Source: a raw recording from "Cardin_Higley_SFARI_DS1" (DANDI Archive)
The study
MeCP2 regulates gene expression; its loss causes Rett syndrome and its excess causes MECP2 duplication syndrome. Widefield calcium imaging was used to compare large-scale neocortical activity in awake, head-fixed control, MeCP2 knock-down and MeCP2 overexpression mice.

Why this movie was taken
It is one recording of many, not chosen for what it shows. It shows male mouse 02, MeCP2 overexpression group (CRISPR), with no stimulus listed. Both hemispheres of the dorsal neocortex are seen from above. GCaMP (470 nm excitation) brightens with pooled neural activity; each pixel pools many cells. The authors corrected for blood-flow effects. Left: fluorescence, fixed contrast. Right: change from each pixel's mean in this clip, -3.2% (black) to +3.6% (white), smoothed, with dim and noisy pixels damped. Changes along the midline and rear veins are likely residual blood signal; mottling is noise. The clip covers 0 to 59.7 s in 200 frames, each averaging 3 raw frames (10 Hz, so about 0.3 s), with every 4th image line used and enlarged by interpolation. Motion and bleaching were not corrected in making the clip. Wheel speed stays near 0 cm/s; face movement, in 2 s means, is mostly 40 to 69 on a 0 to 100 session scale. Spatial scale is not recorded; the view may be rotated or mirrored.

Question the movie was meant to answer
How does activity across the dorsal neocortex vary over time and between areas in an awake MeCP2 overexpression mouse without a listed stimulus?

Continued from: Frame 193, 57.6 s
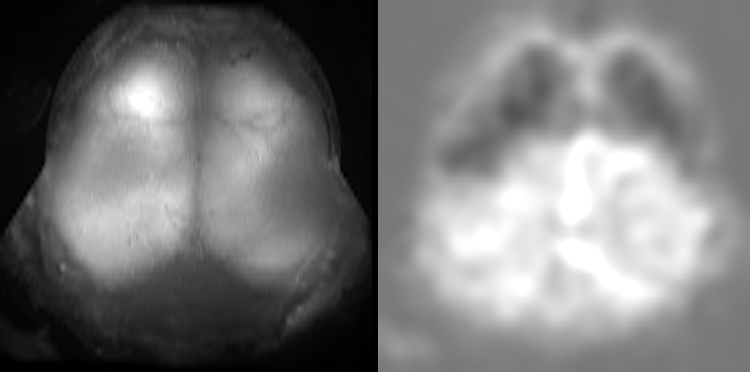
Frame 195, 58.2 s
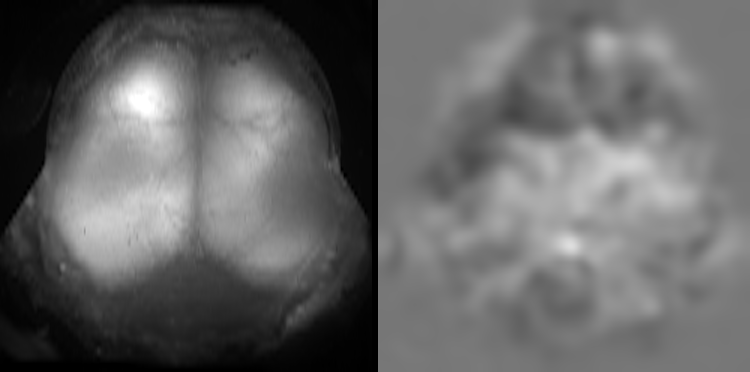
Central and posterior cortex hold their shared high for one more frame, then lose most of it, while frontal cortex stays low or near average. At 57.9 s probable somatosensory, visual and retrosplenial areas are still nearly 3% above average on both sides; by 58.2 s posterior areas are only about 0.5% above average, and an excess of about 1.4% remains in central cortex, just behind the frontal border. Neurons there have probably lost common thalamic or callosal drive, with somatosensory areas perhaps keeping some input longer.

The paired lows in probable motor cortex deepen slightly, by about 0.5%, as the surge collapses rather than lifting, which argues against suppression by the surge and supports separately reduced frontal input.

By 57.9 s the flare along the midline and rear vein has shrunk largely to the confluence, yet the cortex stays high, so large-vessel signal explains less of the surge than I suggested. Still, posterior cortex loses about four fifths of its excess in one 0.3 s frame, quick for calcium clearance, and tissue behind the cortex dims with it, so diffuse blood signal may contribute.

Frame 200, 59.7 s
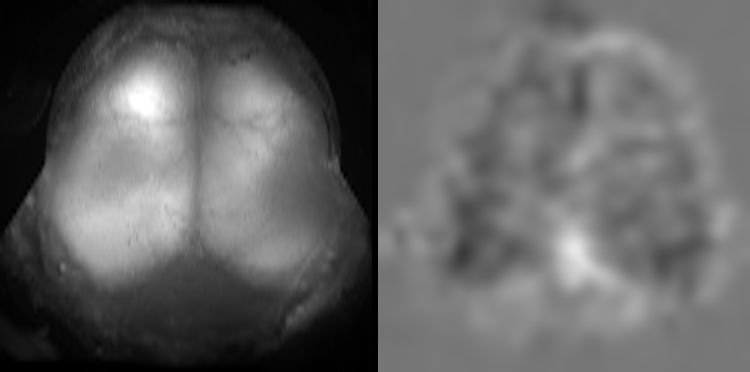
The front-back split dissolves, and the cortex ends the clip in a mild low, deepest in lateral and posterior areas. By 58.5 s the central excess has shrunk to medial tissue, while the frontal lows largely lift, more completely in one hemisphere. Lateral and posterior cortex, probably including visual areas, then sits slightly below average on both sides through 59.7 s, as expected if neurons there lose common thalamic or callosal drive and calcium clears. A faint medial central excess fades more slowly.

Frontal recovery comes just after the central surge ends, which alone would suggest opposition, but the frontal low began well before the surge, so the two regions do not simply alternate. A shared artefact remains possible: in other awake mice, arousal-linked blood signals go up in sensory cortex but down in frontal cortex (PMC11209646), so imperfect blood correction could add to such a split.

The venous confluence flares from 59.1 s and extends along one rear vein by 59.7 s while neighbouring cortex is low, so it is probably vascular. Over the minute, bilateral rises and front-back splits recur irregularly, but one animal cannot link them to excess MeCP2.

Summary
Thalamic, callosal, corticocortical and neuromodulatory inputs can depolarise many cortical neurons together; calcium enters, GCaMP brightens, and the signal fades as drive falls and calcium clears. Here, both hemispheres mostly fluctuated together, but front and back often diverged. A brief cortex-wide rise came at 2.1 s. Frontal cortex held a paired rise from 5.4 to 8.1 s, before a broad rise peaked near 9.0 s and collapsed by 10.2 s. Posterior cortex was high at 13.2 s, and broad rises followed at 15.6 and 21.9 s. Central and posterior areas, probably somatosensory, visual and retrosplenial, surged by 2 to 3.5% at 24.9, 29.4 to 29.7 and 57.3 to 57.9 s, and by about 1% at 45.3, 50.4 and 53.1 s, while frontal cortex, probably motor, stayed low or rose less. The deepest low, about 2% below average everywhere, came at 33.6 to 33.9 s, with strong darkening of the large veins; activity then stayed low and patchy until about 45 s. A broad low came at 52.5 s, and the clip ended with a mild, mainly posterior low. Midline and venous flares suggest that blood signal exaggerated several peaks; sideways brain movement was too small to do so.

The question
The movie answers this partly. Activity alternates irregularly between bilateral rises (2.1, 9.0, 15.6, 51.3 s), shared lows (10.2, 33.9, 40.5, 52.5 s) and weak, patchy states (21.6, 42.6 s). Gaps between rises range from about 1 to 12 s, and the signal shows no repeating cycle beyond chance. Between areas, the main contrast is front versus back: frontal cortex leads at 5.4, 11.1 and 51.3 s, while central and posterior cortex dominates at 13.2, 24.9, 29.4 and 57.6 s. Matching central and posterior areas of the two hemispheres are tightly correlated (about 0.95), frontal ones slightly less (0.83), as expected from other awake mice (PMC6510533); one-sided lateral excess appears at 16.5 and 38.4 s. Area names are inferred, and residual blood signal leaves amplitudes uncertain. One uncontrolled animal cannot show whether excess MeCP2 causes any of this, nor can near-stationary running alone establish arousal state.

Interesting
1. Central-posterior surges repeatedly spare frontal cortex (24.9, 29.4, 57.6 s). Sensory and motor networks could receive separate drive. I am fairly sure of the pattern, unsure of its cause. Before 57.6 s the frontal low came first and grew shallower as the surge built, which argues against suppression. However, arousal-linked blood signals can themselves go in opposite directions in sensory and frontal cortex (PMC11209646). In another clip of this mouse, frontal cortex rose weakly with every large surge, so full sparing is not a fixed trait. Blood-volume recordings, then frontal electrophysiology or silencing, would test this.

2. From 33.3 s the whole cortex and its large veins dim together for about two seconds, after the sinus flared bright at 31.8 s, while face movement is near the top of its range. A vascular response to arousal, loss of common neuronal drive, or both could explain it. Confidence that blood signal contributes is moderate. Simultaneous blood-volume imaging, pupil recording and electrophysiology would test this.

3. At 29.4 s one medial central patch, probably limb or trunk somatosensory cortex, exceeds its opposite partner (3.3 against 2.8%) and does so again as both fade at 30.0 to 30.3 s. Both start at 29.1 s, so this looks like unequal strength, not a lead; at 29.7 s the display saturates. Unequal thalamic input or indicator expression could explain it. Confidence is low, from one event. Unsaturated, faster imaging of repeated events and callosal silencing would test it.

